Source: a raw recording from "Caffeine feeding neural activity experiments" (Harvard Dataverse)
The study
Five starved, tethered female Drosophila were imaged in repeated 4-min trials before, during and after drinking sucrose alone (one fly), or sucrose with 8 mg/ml (one fly) or 40 mg/ml caffeine (three flies). Controls are pre-feeding trials and the sucrose-only fly; trials of one fly are repeated measures.

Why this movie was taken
It is one whole post-feeding trial of high-caffeine fly 1 (40 mg/ml caffeine + 8 mg/ml sucrose), beginning 9.3 min after the feeding trial began. All neurons express GCaMP6f (calcium) and tdTomato (anatomy). Top left: two-photon cross-section of the cervical connective, axons between brain and nerve cord, dorsal up (inferred), GCaMP green, tdTomato magenta, not motion-corrected; 0.48 µm/px across. The paired giant fibres lie at the dorsal midline. Top right: motion-corrected GCaMP dF/F (black 0 or less, blue 40%, red 100%, orange 200%, yellow 300%, white 400% or more) relative to this trial's dim frames; residual motion can mimic signal, mainly at edges. Bottom: synchronised side view, head right, on an air-supported ball, scale unknown. 243 frames, 0.986 s each, 0-239.5 s; time-averaging blurs legs and ball, so steps are not resolved.

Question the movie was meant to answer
Does activity in the connective change during this trial after caffeine feeding, where and when, and how does it relate to visible behaviour?

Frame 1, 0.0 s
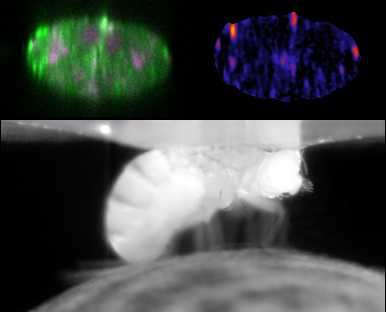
The cervical connective is the fly's neck cable. Descending axons carry brain commands to the nerve cord's leg and wing circuits, and ascending axons report body state back. Here it is cut in cross-section, so each spot is an axon or bundle. GCaMP6f reports calcium, which rises when axons spike, while tdTomato marks anatomy. The paired giant fibres, large-calibre escape neurons, are the two round profiles flanking the dorsal midline, dim in GCaMP against their tdTomato.

Caffeine is known to block mammalian adenosine receptors, inhibit phosphodiesterases and, at high doses, release calcium from internal stores. In flies its waking effect does not need the one known adenosine receptor and works through dopamine (PMC4751479), so it could alter arousal, firing or calcium handling. This trial asks whether that happens minutes after a 40 mg/ml meal.

At present most of the connective is near its within-trial baseline, with sparse activity: hot spots at the dorsal midline, one dorsolateral region and the opposite lateral rim, plus weaker central signal. The rim spots could be residual motion. The giant fibres show no clear rise. The fly's blurred legs indicate movement, probably walking, so some of these axons may carry locomotor signals. Its abdomen is large and rounded, compatible with a full crop, though eggs could contribute and no pre-feeding view is shown here.

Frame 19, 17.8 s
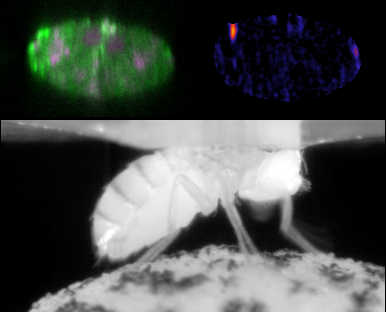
The fly goes from running to standing, and the connective quiets with it, though not all at once. The blurred legs and ball show sustained locomotion through 8.9 s, probably walking. The ball slows at 11.9-12.9 s, a second burst follows until about 16 s, and by 17.8 s it is sharp under mostly planted legs. The abdomen, curled during the first run, straightens from 12.9 s and curls again only briefly at 15.8 s. A blurred bulge under the head at 17.8 s is probably the proboscis moving, though a foreleg is possible.

The dorsal-midline axon, or small bundle, rises in surges, to about 100% dF/F at 3.0 and 6.9-8.9 s, with a dip to about 30% at 4.9 s while running continues, and is below 20% by 11.9 s. In the second burst it regains only about a third of its peak, beside an equally bright neighbour. It may carry a locomotor drive or state signal, but not simply speed.

The dorsolateral and opposite rim spots, dark for most of the first run, climb together from 13.9 s, the dorsolateral one to about 130% at 16.8 s, and are already falling at 17.8 s. They may be a left-right pair of axons or shared edge motion. The giant fibres remain dim, so no caffeine-linked rise is visible there so far.

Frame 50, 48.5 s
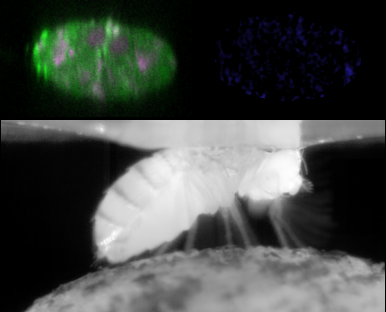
The fly alternates short bouts of locomotion with standing and foreleg sweeping, and the connective answers the first bout most strongly. While the fly stands to 21.8 s, the dorsolateral and opposite rim spots fade to baseline in about 3 s. When the ball blurs for most of 22.8-27.7 s, with the forelegs sweeping ahead of the head, both climb again, the dorsolateral one to about 155% dF/F at 26.7 s, with a weak rise across much of the connective. Both then decline gradually over about 7 s, partly while the fly stands at 28.7-29.7 s, so they do not report standing itself. This shared, slow time course suits calcium in a left-right pair of axons better than a jump of the tissue, though edge motion may add to it.

Brief ball movements at 30.7, 39.6 and 42.6 s bring only weak central and rim signal, so bouts differ in what they recruit. The dorsal-midline signal stays low, at about 20% or less, even in the first run, weakening a simple locomotor-drive explanation.

At 38.6 and 47.5 s a clear lobe hangs below the head, strengthening the case for proboscis extension, with no matching calcium rise. The forelegs are probably reaching or searching, though grooming is possible. The giant fibres remain dim, and no sustained caffeine-linked rise is visible.

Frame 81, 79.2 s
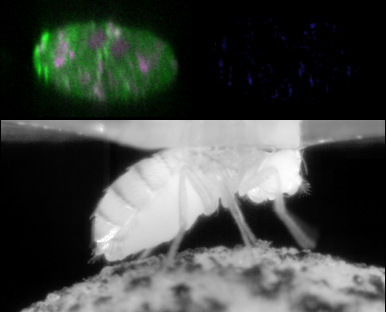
Two brief runs and the pauses around them engage different dorsal axons. The fly stands at 50.5-53.4 s while its forelegs sweep, runs at 54.4-55.4 s, stands again with probable proboscis extension at 61.4-62.3 s, runs at 63.3 s, and from 66.3 s mostly stands and sweeps, apart from a brief ball movement near 70 s.

The dorsal-midline axon or bundle brightens with both runs, to about 70% dF/F at 55.4 s and 40% at 63.3 s, in raw GCaMP too, and is back near baseline within about 2 s each time. This partly restores a locomotor link that I had weakened, though the quiet 22.8 s run suggests it signals only some bouts. Central and lateral spots rise in the same two frames at one dorsoventral level, so movement during scanning could explain them.

A second dorsal profile beside it, above one giant fibre, does the opposite. It flashes at 50.5 s and about twice as strongly at 67.3 s, with a new bright spot in raw GCaMP, and fades over about 2 s each time. Both flashes begin with the ball sharp and the forelegs sweeping, and a probable proboscis extension follows the second. In other flies some descending axons near the giant fibres are active at rest (PMC9605690), so this may be one; a link to the forelegs or proboscis is a guess.

The giant fibres themselves stay dim, and the near-silent connective at 79.2 s shows no sustained caffeine-linked rise.

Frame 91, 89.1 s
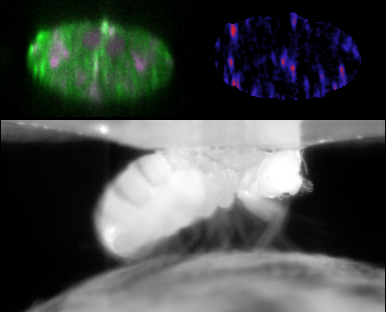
The connective is recruited in step with locomotion, and more strongly in the larger bout. While the fly stands at 81.2 and 82.1 s, both forelegs are planted yet a blurred lobe protrudes below the head. That makes proboscis extension the likely explanation and a foreleg unlikely. The connective stays nearly silent, so this action, like the foreleg sweeping at 86.1 and 87.1 s, engages few of the axons resolved here.

A brief ball movement at 84.1 s brings weak dorsal-midline, central and lateral signal, which is gone by 86.1 s. When the fly runs at 89.1 s, with all legs and the ball blurred and the abdomen curled down, much the same pattern returns more strongly and widely. The dorsal-midline profile also brightens in raw GCaMP, favouring real locomotor-related calcium there. The connective shifts during both bouts, however, so displacement could produce the aligned lateral spots. The giant fibres remain dim, and the quiet between bouts argues against a sustained caffeine-driven rise so far.

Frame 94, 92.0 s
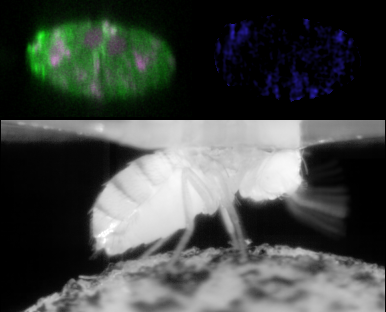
The fly switches from running to standing with its forelegs sweeping, and the connective quiets in stages rather than all at once. At 90.1 s the ball still blurs, but the abdomen is already straightening and a foreleg reaches forward. By then the central and lower lateral spots have largely faded, so they do not track running throughout. They may mark its vigour or the abdomen's curl, or reflect displacement at 89.1 s.

The dorsal-midline signal lasts to 90.1 s and falls at 91.0 s as the ball slows, again favouring a locomotor link. The dorsolateral spot instead peaks at 90.1 s, outlasts the others at 91.0 s, and is only weak at 92.0 s. Sweeping continues after it fades, so it probably does not encode that action. It could report the transition between actions, with slow calcium clearance, or edge motion.

The giant fibres remain dim, and this rapid return toward baseline again argues against a sustained caffeine-driven rise.

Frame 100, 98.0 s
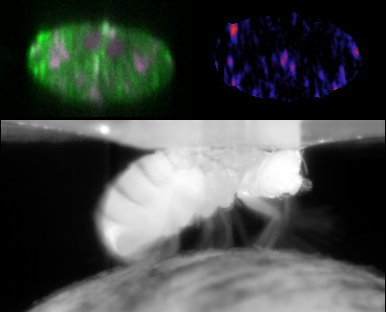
The fly makes one short run, pauses for foreleg and proboscis movements, then starts another, and the connective responds mainly around the runs. While it stands at 93.0 and 96.0 s, a rounded lobe hangs below the head, probably the extended proboscis, and the connective is nearly silent. Proboscis motor neurons lie in the brain, so their commands need not pass through the neck. Some ascending axons do build up activity over trains of extensions in other flies (PMC10076225), so the silence here may only mean too few extensions or axons too small to resolve.

The ball and legs blur at 94.0 s with only weak central signal. Central signal returns at 97.0 s and strengthens at 98.0 s as the second run continues with the abdomen curling, perhaps as calcium builds or effort rises. The dorsal-midline signal stays weak, again arguing against a general running drive. The dorsolateral spot is high at 95.0 s just after the first run but still rising at 98.0 s during the second, so it is not purely a run-ending signal. The opposite rim changes in step with it. Displacement may contribute to the spots, especially at the rim.

The giant fibres stay dim, and near-silence between runs again shows no sustained rise.

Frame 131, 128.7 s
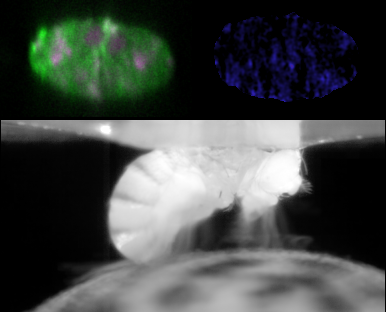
The fly now runs almost without pause, and parts of the connective rise and fall independently within the run, so a single shared arousal level does not explain them. The ball stays blurred and the abdomen mostly curled. Averaged over the connective, GCaMP sits at about 9% dF/F, against about 4% in the preceding 40 s of mostly standing, an elevation that lasts as long as the locomotion and probably belongs to it.

The dorsal-midline profile pulses, to about 90-125% at 100.0, 103.9-104.9, 121.7 and 126.7 s, in raw GCaMP too, and drops to near baseline at 118.8 s although running continues. It may report turns or a walking mode. In other flies many walking-related descending axons encode turning and only weakly speed (PMC9605690), but ball direction was not measured here.

The dorsolateral spot stays raised to 118.8 s, with the opposite rim following it, then both fade to baseline by about 123 s while the fly still runs. That weakens my idea that it marks transitions, and the gradual shared decline makes edge motion less likely than a left-right pair of axons. Central and lateral spots, clear at 107.9 s and weak at 102.9 and 118.8 s, follow neither, and displacement may contribute. At 123.7 s the proboscis is probably extended with the dorsal-midline profile high, but earlier extensions lacked this signal.

By 128.7 s focal signals are gone while the legs still move. The giant fibres stay dim.

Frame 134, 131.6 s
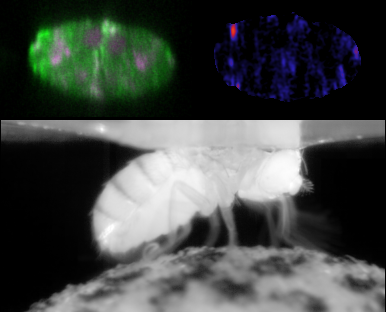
The fly ends a run and settles into standing with its forelegs sweeping, while the dorsolateral spot re-emerges separately from the rest of the connective. At 128.7 s the legs and ball blur heavily and the abdomen is curled, yet GCaMP is only weak and diffuse, so even fast running need not raise focal signal here. The ball slows at 129.6 s, moves again at 130.6 s and is sharp by 131.6 s, as the abdomen progressively straightens.

Small central spots appear at 129.6 s, then fade. They may be a brief response to slowing, or displacement, since lateral spots appear with them. The dorsolateral spot instead climbs over three frames and is strongest during standing. This partly revives its link to ending a run or straightening the abdomen, although its earlier persistence shows neither is required; edge motion remains possible.

The dorsal-midline signal stays weak and the giant fibres dim, with no sustained connective-wide rise.

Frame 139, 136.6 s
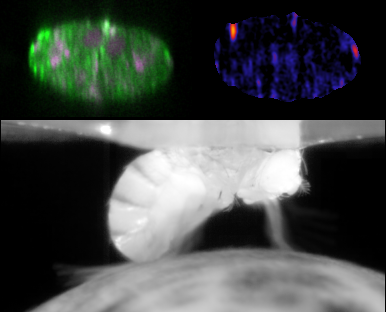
The fly breaks from a brief pause into a run that lasts through 136.6 s, recruiting parts of the connective at different times. By 132.6 s the ball and legs blur, and small central spots appear. Averaged over the connective, GCaMP peaks at 133.6 s at about 19% dF/F, matching the highest level so far, and falls back to about 10% while running continues. The central spots lose focus by 134.6 s, so they may mark the start of the run, although displacement could also contribute.

The dorsal-midline profile responds later, peaking at about 90% at 135.6 s and weakening by 136.6 s. Raw GCaMP brightens there too, favouring real calcium. Here it cannot signal run onset; it may report later vigour, turning or posture, because the abdomen curls progressively and faint leg streaks now reach ahead of the head and behind the abdomen, probably wider leg swings.

The dorsolateral spot more than doubles as the run starts, from about 70% at 131.6 s to 165% at 133.6 s, then declines. The opposite rim nearly triples and declines with it. This rise at the start of a run counts against a link to stopping or abdominal straightening, and the shared time course again suits a left-right pair, though tissue movement could add to it. The giant fibres remain dim.

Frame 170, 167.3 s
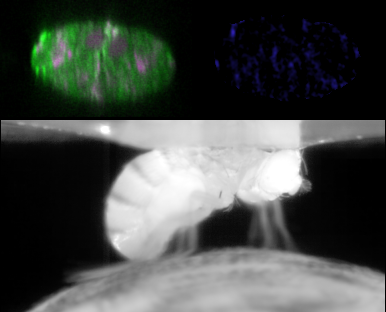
The fly runs for nearly all of this period, with the abdomen mostly curled and pauses of only a second or two at 150.4 and 164.3-165.3 s, and two sets of axons pulse independently within the run.

The dorsal-midline profile surges at about 139.5-146.5, 151.4-152.4 and 155.4-157.4 s, mostly to 60-90% dF/F and in raw GCaMP too, but dips to about 20% or less at 148.5 and 154.4 s with the ball still blurred. It is near zero at 165.3-167.3 s although running resumes by 166.3 s. Running and a curled abdomen are therefore not enough; turning or a particular walking mode could be what it follows.

The dorsolateral spot and opposite rim rise and fall together in slower waves, the former reaching about 170% at 144.5-145.5 s, 140% at 153.4 s and 130% at 164.3 s, with a trough near 10% at 158.3 s. The later two peaks come as the forelegs reach ahead of the head, so these axons may accompany foreleg reaching.

Central and lateral spots appear together at 141.5, 152.4 and 162.3 s, when the forelegs look more bent and widely blurred. They may follow a particular leg action, although shared displacement could also produce them. Their recurrence corrects my suggestion that the central spots mark run onset. The giant fibres stay dim, and the near-silent ending shows that running alone does not hold the connective active.

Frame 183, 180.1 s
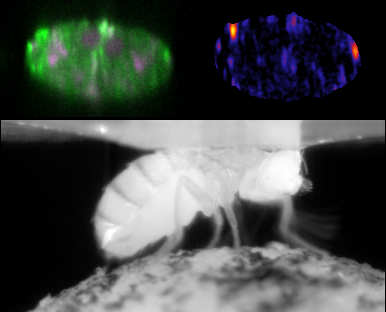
The fly moves from sustained running to standing with its forelegs sweeping, and the connective's active regions change in sequence. The dorsal-midline profile is raised alone from 168.2 to 171.2 s, to about 75-100% dF/F and in raw GCaMP too, while central and lateral regions stay near baseline. Shared displacement would not easily produce this, so calcium there is probably real. It is weak at 172.2-174.2 s while the ball still blurs and the abdomen stays curled, so running alone again does not sustain it.

From 175.2 s central and lateral signal returns, and the dorsolateral and opposite rim spots begin a steady climb, the dorsolateral one from about 10% at 175.2 s to 60% at 177.2 s and 150% at 180.1 s. By then the ball is sharp, the abdomen straighter and the other legs planted. The climb starts about four seconds before the stop, while the fly still runs with its abdomen curled, so it is not a response to stopping. It may accompany the forward foreleg reaching that develops over the same seconds. The tissue also shifts and may contribute, but a gradual rise in both spots fits calcium better. The giant fibres stay dim.

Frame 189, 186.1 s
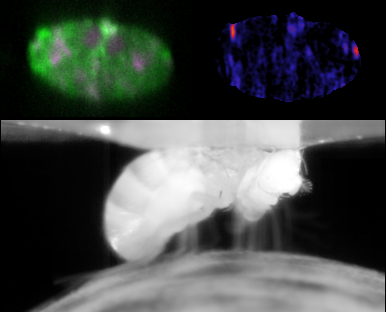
The fly comes to a complete stop for about 2-3 s, then launches into a run, and most of the connective follows with weak, brief signal. At 181.1 and 182.1 s all visible legs are planted and sharp, and the connective is nearly silent apart from the dorsolateral and opposite rim spots. Both are already declining, the dorsolateral one from about 150% dF/F to 90% by 183.1 s, so they outlast the movement rather than report stillness. Lingering activity or slow calcium clearance would do this, and no held posture is needed.

The ball and legs already blur at 183.1 s with little calcium change. Small central and lateral spots appear at 184.1 s, with a modest renewed rise in the dorsolateral and rim spots, and merge into weaker, diffuse signal by 185.1 s, much as at the 132.6 s run start, though displacement remains possible. The dorsal-midline profile stays weak throughout, at roughly 15-30%. By 186.1 s the abdomen curls, a lobe below the head is probably the proboscis extended during running, and the dorsolateral spot weakens, although the raw section also changes, suggesting a focal shift. The giant fibres stay dim, and the near-silent stop again argues against sustained connective-wide activation.

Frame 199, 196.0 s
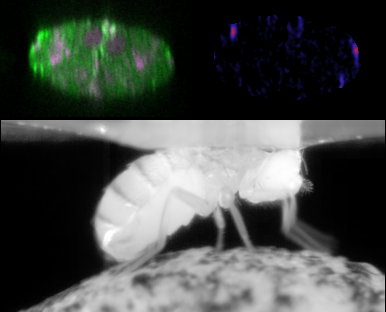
The fly completes two runs, each ending in standing with the forelegs sweeping, and the connective goes through a similar sequence both times. At 188.0 s, while ball and legs still blur, dorsal-midline, central and lateral spots rise together. By 189.0 s the ball is sharp and the abdomen straighter, and only the dorsolateral and opposite rim spots stay high. The connective is nearly silent at 191.0 s in the second run, when a lobe below the head is probably the proboscis, so running with a curled abdomen does not by itself raise these signals. The midline, central and lateral spots return at 193.0 s and strengthen at 194.0 s with the abdomen still curled; again only the rim spots outlast the stop.

The dorsolateral spot climbs from about 20% dF/F at 193.0 s to 80% at 195.0 s and is back to 45% by 196.0 s. It therefore rises during the last seconds of the run and then decays through the pause, rather than marking stopping or straightening, and the opposite rim does the same. The central spots here come late in runs, so the run-start resemblance I drew at 184.1 s was not specific. Their alignment still allows displacement, but the dorsal-midline profile brightens in raw GCaMP at 194.0 s, favouring real calcium. The giant fibres remain dim, with no sustained connective-wide rise.

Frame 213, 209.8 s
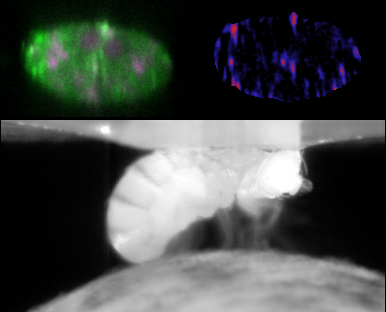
The fly moves through foreleg sweeping, stillness with proboscis movement and then running, and most of the connective is quietest during the stillness. At 197.9 s the forelegs sweep widely while the ball blurs, with weak, widespread signal. From 198.9 to 205.9 s the ball pattern stays sharp and most legs are planted, and the dorsolateral and opposite rim spots fade to baseline by about 201 s.

One profile does the reverse. The second dorsal profile beside the midline one, above a giant fibre, flashes at 200.9-201.9 s, to roughly half the strength of its 67.3 s flash, as the forelegs come to rest and a lobe appears below the head. At 202.9 and 204.9 s the lobe is probably the extended proboscis and this signal has gone, so it does not follow extension as such. A rest-related axon, or one tied to the switch into this posture, remains a guess.

The dorsolateral and rim spots return at 207.8 s with central and lateral spots as the forelegs and ball blur. After a dip at 208.8 s they are stronger by 209.8 s, joined by the dorsal midline, as running intensifies and the abdomen curls, consistent with locomotor recruitment. The raw section is displaced and blurred by then, however, so motion could inflate these rises. The giant fibres remain dim, with no sustained connective-wide activation.

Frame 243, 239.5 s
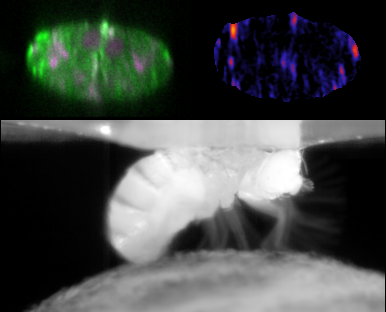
The fly runs to the end with its abdomen mostly curled, while two sets of axons alternate on their own time courses. The dorsal-midline profile surges to about 110-120% dF/F at 214.8-215.7 s and 100% at 224.7 s, almost alone, with raw GCaMP brighter too, and falls to about 15% at 211.8-212.8 and 235.5 s although the ball still blurs. This favours real calcium over displacement and rules out simple speed coding; turning is a plausible guess.

The dorsolateral and opposite rim spots move together in slower waves, peaking at 210.8, 221.7, 226.6, 232.6 and 239.5 s and silent from 213.8 to 217.7 s. They are higher when the forelegs reach ahead of the head and lower when they do not, so these axons, probably a left-right pair, may be tied to that foreleg movement. Central and lateral spots tend to rise with them and track tissue shift more closely, so they are less certain. At 234.6-235.5 s the proboscis probably extends during movement as the pair's signal is already falling.

The giant fibres remain dim to the end. Activity is intermittent and behaviour-linked. Because dF/F uses this trial's own baseline, a constant caffeine effect would be hidden; testing it requires pre-feeding and sucrose-only trials.

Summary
The neck connective carries brain commands to leg and wing circuits and body feedback to the brain, so its axons can follow movement, posture or state. Over 239.5 s the fly ran at first, mostly stood with foreleg sweeping and short runs from about 18 to 97 s, ran almost without pause to 179 s, and then mixed runs with two clear stops before a last long run. GCaMP6f averaged over the connective was about 9% dF/F in running frames and 4% in standing ones.

A dorsal-midline axon or small bundle averaged about 46% in running and 5% in standing, but pulsed within runs, to about 100% or more (3.0, 104, 121.7, 126.7, 171.2, 215.7 s), and was low in others (22.8, 128.7, 191.0 s). A dorsolateral spot and the opposite rim rose and fell together in slower waves, often outlasting movement by seconds. A second dorsal profile, above one giant fibre, flashed only briefly in pauses (50.5, 67.3, 200.9-201.9 s). The giant fibres stayed dim.

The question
Partly. Activity changes during this trial and follows behaviour. The average rises while the fly runs and falls when it stands (70-88, 199-206 s), so the long elevation from 97 to 179 s matches locomotion rather than a drug time course. The dorsal midline is most convincing because raw GCaMP rises too and neighbours can stay quiet (168.2-171.2, 214.8-215.7, 224.7 s). Central and lateral spots are less certain, because tissue displacement accounts for nearly half of their variation.

The movie cannot show that caffeine caused any of this. A sucrose-only fly imaged 24 min after feeding shows a similar coupling of connective activity to ball movement (correlation about 0.6 in both), with a dorsolateral and opposite rim pair of its own, so the pattern does not require caffeine. That is one other fly at another time, pre-feeding trials were not available, and each trial's own dim frames set its baseline, which would hide a constant effect.

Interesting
First, the dorsal-midline profile pulses within running. It could report turning, vigour or a walking mode. In other flies many walking-related descending axons encode turning and only weakly speed (PMC9605690). I am fairly confident of the calcium rise, not of its meaning. Ball rotation measurements and sparse labelling, then silencing, would test it.

Second, the dorsolateral and opposite rim spots stay correlated at 0.92 after measured displacement is removed, which explains only about a quarter of their variation. They are probably a left-right pair. During long runs they are higher when the forelegs reach ahead of the head, here and more weakly in this fly's next trial. Unmeasured focal shift could still add to them. Leg tracking with single-pair labelling would test the link.

Third, the second dorsal profile lights up mainly when the fly stands, again in its next trial. Descending axons active at rest lie near the giant fibres in other flies (PMC9605690), so it may be one; only three episodes occur here. Proboscis extension in pauses came with little signal in most axons, although some ascending axons elsewhere count extensions (PMC10076225). The abdomen usually curls in runs; whether crop, eggs or posture shapes it is a guess.

